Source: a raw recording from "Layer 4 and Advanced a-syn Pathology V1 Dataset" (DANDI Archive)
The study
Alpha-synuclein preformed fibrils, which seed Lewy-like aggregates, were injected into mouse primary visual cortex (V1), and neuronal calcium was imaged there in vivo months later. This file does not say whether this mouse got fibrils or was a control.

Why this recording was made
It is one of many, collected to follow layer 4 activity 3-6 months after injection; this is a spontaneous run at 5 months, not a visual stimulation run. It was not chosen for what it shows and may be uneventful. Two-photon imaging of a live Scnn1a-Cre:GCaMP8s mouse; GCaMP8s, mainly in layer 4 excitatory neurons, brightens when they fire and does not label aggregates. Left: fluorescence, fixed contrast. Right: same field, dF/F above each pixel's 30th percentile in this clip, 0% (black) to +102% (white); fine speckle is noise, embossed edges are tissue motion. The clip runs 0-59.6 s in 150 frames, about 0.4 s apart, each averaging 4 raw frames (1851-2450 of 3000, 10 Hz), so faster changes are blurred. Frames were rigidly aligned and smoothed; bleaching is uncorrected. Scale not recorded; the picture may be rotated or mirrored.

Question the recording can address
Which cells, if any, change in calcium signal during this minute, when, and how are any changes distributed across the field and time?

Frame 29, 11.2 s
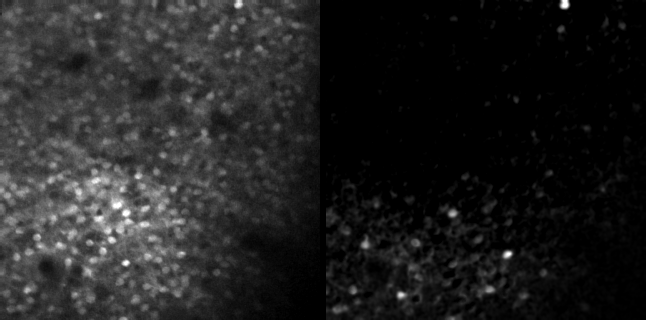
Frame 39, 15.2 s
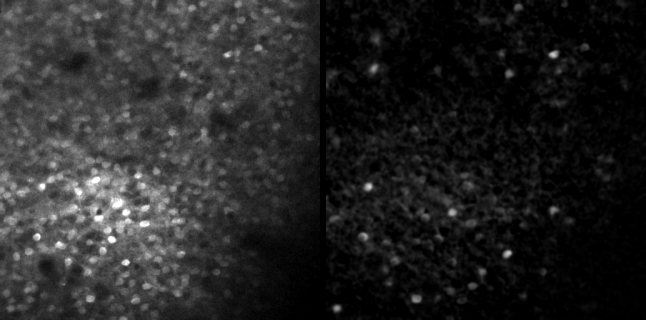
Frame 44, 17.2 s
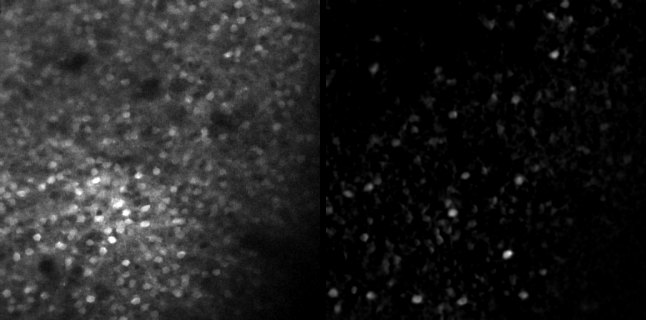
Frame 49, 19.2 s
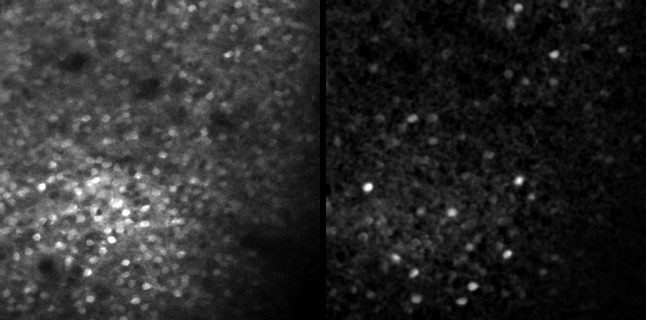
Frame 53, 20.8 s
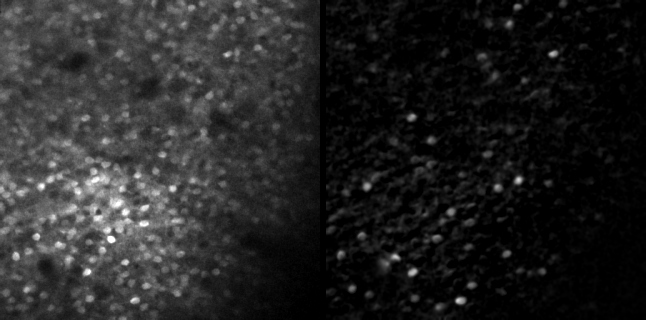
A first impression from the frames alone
Two separated neurons share the same two long active epochs, about 20 s apart. Matched by position across the sampled frames, the inner patch cell stands out at 11.2-20.8 s and again at 42.4-50.8 s. The lower margin cell stands out at 10.0-20.8 s and again at about 42.4-47.6 s. Both are weak or absent in most sampled frames between about 24 and 38 s. The notes describe each epoch but do not link them. Each epoch starts close to a field-wide light loss, and these losses probably follow movement, so the cells could be driven by arousal or locomotion state (known to modulate V1 firing), or could be seen well only at one focal depth. Against focus alone, the inner cell is not obvious at 59.6 s, during the third light loss, although the lower cell is faintly present then.

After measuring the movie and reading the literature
Two neurons twice active together, probably not partners
Two nerve cells in a mouse's visual cortex brightened together for about ten seconds, twice in one minute, but in another recording of the same field they did not do so, and a pair this striking could turn up by chance among the 166 active cells.

The cause of this event could not be tested: no running, pupil or depth record exists, and the best indirect test went against a simple movement drive. What follows separates what is seen from what is guessed.

Seen: two neurons, one inside the bright patch and one at its lower margin, were both active for about ten seconds, twice in this minute. The first reader's description is right. After dividing each soma by its surrounding neuropil the traces correlate at 0.80, and at 0.84 in frames of normal brightness. The "20 s" is the quiet gap; onsets are about 31 s apart, and the lower cell leads by roughly one second both times.

Is the pair special? Probably not. They are the only 2 of 166 active cells strongly elevated in both epochs. Shuffling gives this in 2.8% of runs if the windows are fixed in advance, but in 16% when the windows are free, which is the fair test because the epochs were picked after viewing. By correlation, 41 pairs do as well. In the gratings recording of the same field, 0 of 1 testable movies, the correlation is -0.22: the lower cell fires repeatedly and the inner hardly at all. Neither follows nine dimmings there, although grating responses could mask an effect.

Is it focus? Each epoch starts around a dimming of about 20%, which ends within seconds while the cells stay bright. The three dimmings share a static change, yet the inner cell is bright in two and at baseline in the third; static images of the two epochs barely match. Against this, slow changes in non-active pixels track both cells, and removing them cuts the correlation to 0.38, or 0.18 with shifts also removed; only 2 of 45 frames could be focus-matched. Some focus contribution remains possible.

The better-supported pattern is in the population of this one movie. Of 166 active cells, 49 are lower in both epochs where shuffles give 16-29, while the number higher in both (13) is not in excess at that threshold. Cell-by-cell changes in the two epochs correlate at 0.37, and 0.29 without the pair, above the shuffles. Low-activity cells show it too (0.25), so focus may contribute here as well.

The likeliest reading is ordinary, partly state-related activity, with the pair as its upper tail; coincidence is a serious rival. That the state is movement or arousal is inferred. Sustained rises and falls around fidgets are already described in visual cortex including Scnn1a mice (PMC9512619), and layer 4 locomotion responses depend on context (PMC5030095). What is left as new is one uncontrolled example. No source paper was found, and nothing here bears on fibrils, because this mouse's treatment is unknown.

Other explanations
1. Coincidence of two independently firing cells, noticed among 166 (about 25%). For: window-free shuffle 16%; ordinary r; shifting this pair reaches the observed r at 8 of 150 offsets including zero; co-activity absent in the gratings run. Against: fixed-window shuffle 2.8%, which is post hoc.
2. Focus as the main cause (about 15%). For: slow changes in non-active pixels track the traces (PC1 r=0.72, 0.79); brightness plus four static PCs explain 75-81% of them, leaving partial r 0.38, or 0.18 with shifts added; only 2 of 45 epoch frames could be focus-matched, so the reader's own refutation test is essentially unmet; low-activity cells share the epochs (r=0.25). Against: static deviation images of the two epochs correlate only 0.17, while the three light losses resemble each other (0.30-0.47), yet the inner cell is 0.59, 0.64 and 0.06 in them. The PCs may contain neuropil activity, so the regression can over-correct.
3. A fixed functional pair (about 5%). Against: in the gratings run the lower cell has transients up to 0.85 while the inner never exceeds 0.19.
4. A fibril effect: cannot be judged; treatment and aggregates are unknown.

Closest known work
PMC9512619 (opened, passages read): nearest. Two-photon imaging of mouse visual cortex including Scnn1a mice; after spontaneous fidgets 12% of cells are 'active' (sustained rise), 13.9% phasic, 21.3% depressed. Same: mixed sustained rises and falls. Different: behaviour was filmed there, responses were stable across events, and mice were not injected with fibrils. Left as new here: only an uncontrolled example in one minute of one mouse from a fibril study.
PMC5030095 (opened, passages read): layer 4 V1 locomotion responses depend on context; excitatory cells largely non-responsive in darkness. PMC7318612 (opened, passages read): V1 z-motion during running makes one synaptic ROI dim and another brighten; supports the focus rival, for boutons far smaller than somata. PMC8643497 (opened, passages read): fibril-injected mice have higher whisking-associated correlations in S1 layer 2/3; different area and layer. PMC8376248 (listing only): spontaneous ensembles in layer 2/3 visual cortex, some transient.

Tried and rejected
Could processing have made it? The 4-frame averaging (0.4 s) and 0.5 px smoothing cannot create 10 s epochs; the right-panel 30th-percentile baseline was avoided for tracing by using the left panel with local rings, though my own traces also use a per-cell 30th-percentile baseline, which only sets the zero. Excerpting matters: 600 of 3000 raw frames hold two epochs, so recurrence is untested. The inner cell's pixels reach the display ceiling (255), so its peaks may be flattened; the lower cell's do not (239). Rigid alignment leaves shifts up to about 0.6 px, too small to move a soma of about 8 px out of its ROI (inference). Brightness loss alone: rejected. Strict focus matching: uninformative, 2 of 45. Static-PC regression: went against the pair (partial r 0.38, 0.18). Light-loss-triggered average in the gratings movie: no effect in either cell, though the lower cell's transients are plainly detected there. Window-free shuffle: not significant. Registration of the other spontaneous run failed. Two scripts failed on a library argument and were rerun.

